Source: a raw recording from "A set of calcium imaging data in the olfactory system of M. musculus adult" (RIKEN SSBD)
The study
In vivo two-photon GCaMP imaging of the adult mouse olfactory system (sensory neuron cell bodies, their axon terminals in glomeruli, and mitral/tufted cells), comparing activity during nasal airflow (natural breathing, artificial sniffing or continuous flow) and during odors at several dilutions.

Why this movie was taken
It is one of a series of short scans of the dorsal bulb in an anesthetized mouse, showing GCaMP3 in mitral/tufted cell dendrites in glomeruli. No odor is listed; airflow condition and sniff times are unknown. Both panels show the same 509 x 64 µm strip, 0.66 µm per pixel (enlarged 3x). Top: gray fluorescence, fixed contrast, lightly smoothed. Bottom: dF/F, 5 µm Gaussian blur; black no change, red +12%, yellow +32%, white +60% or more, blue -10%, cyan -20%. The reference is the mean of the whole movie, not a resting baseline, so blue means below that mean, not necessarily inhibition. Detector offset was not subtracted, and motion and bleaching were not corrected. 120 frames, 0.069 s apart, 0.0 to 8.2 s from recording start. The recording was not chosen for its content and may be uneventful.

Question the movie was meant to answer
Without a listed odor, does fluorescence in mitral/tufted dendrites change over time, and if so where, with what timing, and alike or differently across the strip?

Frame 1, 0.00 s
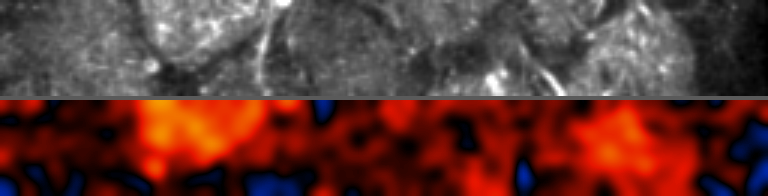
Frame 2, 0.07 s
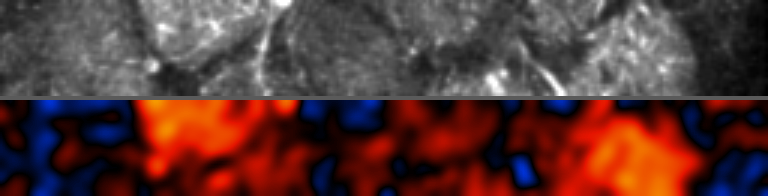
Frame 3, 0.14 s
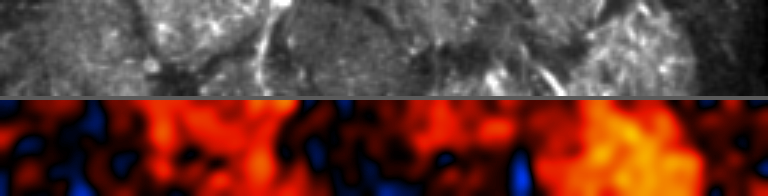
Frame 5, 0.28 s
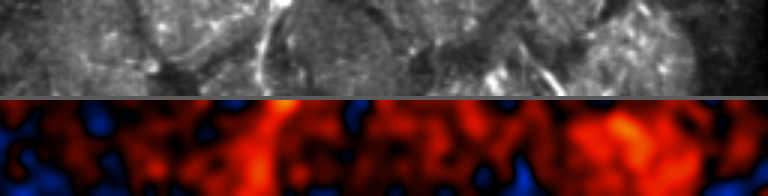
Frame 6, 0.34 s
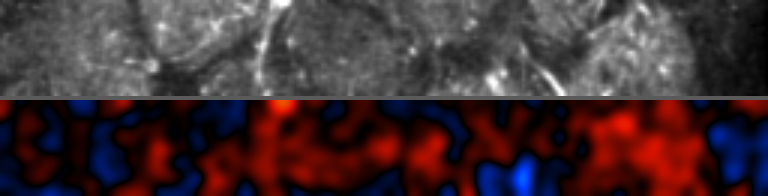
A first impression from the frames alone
Phase mosaic: the upper left tuft opposes its immediate neighbour, while that neighbour pulses with a distant tuft. Seen: at 6.75, 7.44 and 8.20 s the upper left tuft is low while the territory directly below it and the right tuft are both raised. At 4.48 s the upper left tuft is raised and the right tuft low. The notes measure a roughly 2.9 Hz rhythm. Phase therefore changes at a glomerular outline rather than steadily with distance, which argues against one travelling wave or uniform brightness change. Established: breathing-locked activity can differ in latency among receptor channels. Inference: airflow drives separate channels at different phases, possibly sharpened by juxtaglomerular inhibition. Movement in depth could give opposite signs if the two tufts have opposite axial brightness gradients.

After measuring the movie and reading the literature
One smell unit pulses opposite to four neighbours
In one anesthetized mouse recording with no listed odor, one smell-processing unit brightens while four of six other measured regions dim, about 2.9 times a second, and the timing switches at the unit's edge, probably but not provably because breathing drives units at different moments.

What cannot be tested comes first: the files carry no breathing trace, no identified airflow-off control and no calcium-insensitive channel. The near-opposite pattern is one tuft in one movie; neither of two testable movies repeats it reliably.

Within this movie it is real. Dendritic tufts pulse at 2.9 Hz, and the upper-left tuft pulses nearly opposite to four of six other territories. It lies more than 90 degrees from each of the four in at least 10 of 11 time windows, and falls on 16 of 21 pulses of the top-middle tuft. The lower neighbour and right tuft correlate at +0.85 in this band, each at -0.73 to -0.81 with the upper-left tuft. Unfiltered correlations are only borderline (p = 0.04 to 0.09), since that tuft also has slower activity. The left field and round glomerulus are weakly locked and do not join the contrast.

Phase changes over about 14 um at the tuft's outline, unlike a wave or uniform brightness change. Scan delay contributes: corrected, the upper-left tuft and lower neighbour are 138-162 degrees apart, and the neighbour trails the right tuft by 31-39 degrees. Against the top-middle tuft, at equal height, the difference is 165 degrees.

Movement is the main rival. In-plane jitter is over tenfold too small. Against depth movement, nearly all pixels of a tuft share one sign, more strongly where brighter; texture strengthens in phase with each tuft's own mean, and some phases lie 42-48 degrees off the common axis. For it, one axis still holds 86-91% of the strong tufts' variance and a dark margin also pulses. Subtracting that margin keeps the opposition. Activity is favoured, not proven.

Breathing at 2-4 Hz is normal in anesthetized rodents, and two other strips pulse at 2.76 and 2.80 Hz despite different sampling. Movie 70 has a reliable 89-degree step at a border; the apparent opposition in movie 37 fails the window test.

The first reader's description holds with narrowing. Airflow as driver is plausible; inhibition is untested. Different input latency or mitral versus tufted phase (PMC7378796) would suffice, and clean air can suppress some tufted cells (PMC6597857). The probable source, Iwata et al. 2017, concerns sniff-phase coding but could not be opened. This is one clear example of a known kind.

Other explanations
1. Axial movement with breathing and opposite depth gradients (about 18%). For: dx estimate at 2.89 Hz is coherent with the signal (activity can mimic shift); dark margin pulses at 4.5% with coherence 0.97; one axis holds 86-91% of variance in strong tufts. Against: uniform sign, brightness scaling, texture in phase with mean, intermediate phases. Moving out of focus could also dim texture and mean together, so it is not excluded.
2. Rolling-scan delay (real, partial): up to about 40 deg of UL-below; cannot give 165 deg at equal height.
3. Uniform brightness change or additive background (rejected as the cause): no sign reversal at an outline; subtracting the dark-margin trace leaves UL at -158 deg and 4.3%.
4. One travelling wave (under 3%): abrupt step, similar phase again on the far side.
5. Heartbeat alias (about 4%): 2.89 Hz at 14.5 Hz sampling needs about 11.6 Hz, fast for an anesthetized mouse; movies at 16.3 Hz sampling give 2.76-2.80 Hz, where an 11.6 Hz beat would appear near 4.7. Heart rate could differ between recordings.
6. Within the neural account, mitral-dominated versus tufted-dominated dendrites (about 25% of it): their baseline sniff phases diverge; dendrites here cannot be assigned.

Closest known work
Nearest opened: PMC7378796 (opened). OSN glomeruli, tufted and mitral cells lock to sniffing without odor in anesthetized mice; tufted and mitral phases diverge; mitral calcium peaks are broadly spread. Same: odorless locking with diverse phases in calcium signals. Differs: the M/T data are GCaMP6f somata with a breathing reference; the passages read give no phase map across neighbouring M/T glomeruli. Left as new: one example of a near-opposite phase step at a tuft outline, unless Iwata 2017 shows it.
PMC6597857 (opened): clean-air inhalation phasically suppresses some superficial tufted (21 of 231) and mitral cells (2 of 89) while exciting others (22 of 231 sTCs). Same: opposite signs to airflow. Differs: somata, 0.25 Hz artificial inhalation.
PMC13116878 (opened): glomerulus-specific basal activity affected by nostril plugging. Differs: awake, Twitch-2B ratio, basal levels rather than sniff phase.
PMC5179112 (abstract only): MTC excitation then inhibition locked to respiration without odor.
Iwata et al. 2017 Neuron: no PMC id found, not opened; probably the same preparation.

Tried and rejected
In-plane movement as cause (under 0.1% for the estimated jitter). Common background (subtraction keeps the opposition). Off-frequency control: amplitude in all four tested tufts stands out only at 2.885 Hz. Phase-randomised coherence: poor null because surrogates keep the sharp line; replaced by windowed phase. Waveform folding for a calcium-like shape: too noisy. Apparent opposition in movie 37: withdrawn as a repeat after the window test. Movie 88 cannot test timing.
Processing: compression, 8-bit gamma, smoothing, whole-movie reference and single-movie averaging do not create a sign reversal at an outline, and the gray panel shows it without the dF/F step. Smoothing limits how sharp the step can be said to be. Frame interval (0.069 s, versus about 28 Hz in the record) may reflect skipped or averaged frames, so aliasing and scan delay remain uncertain.

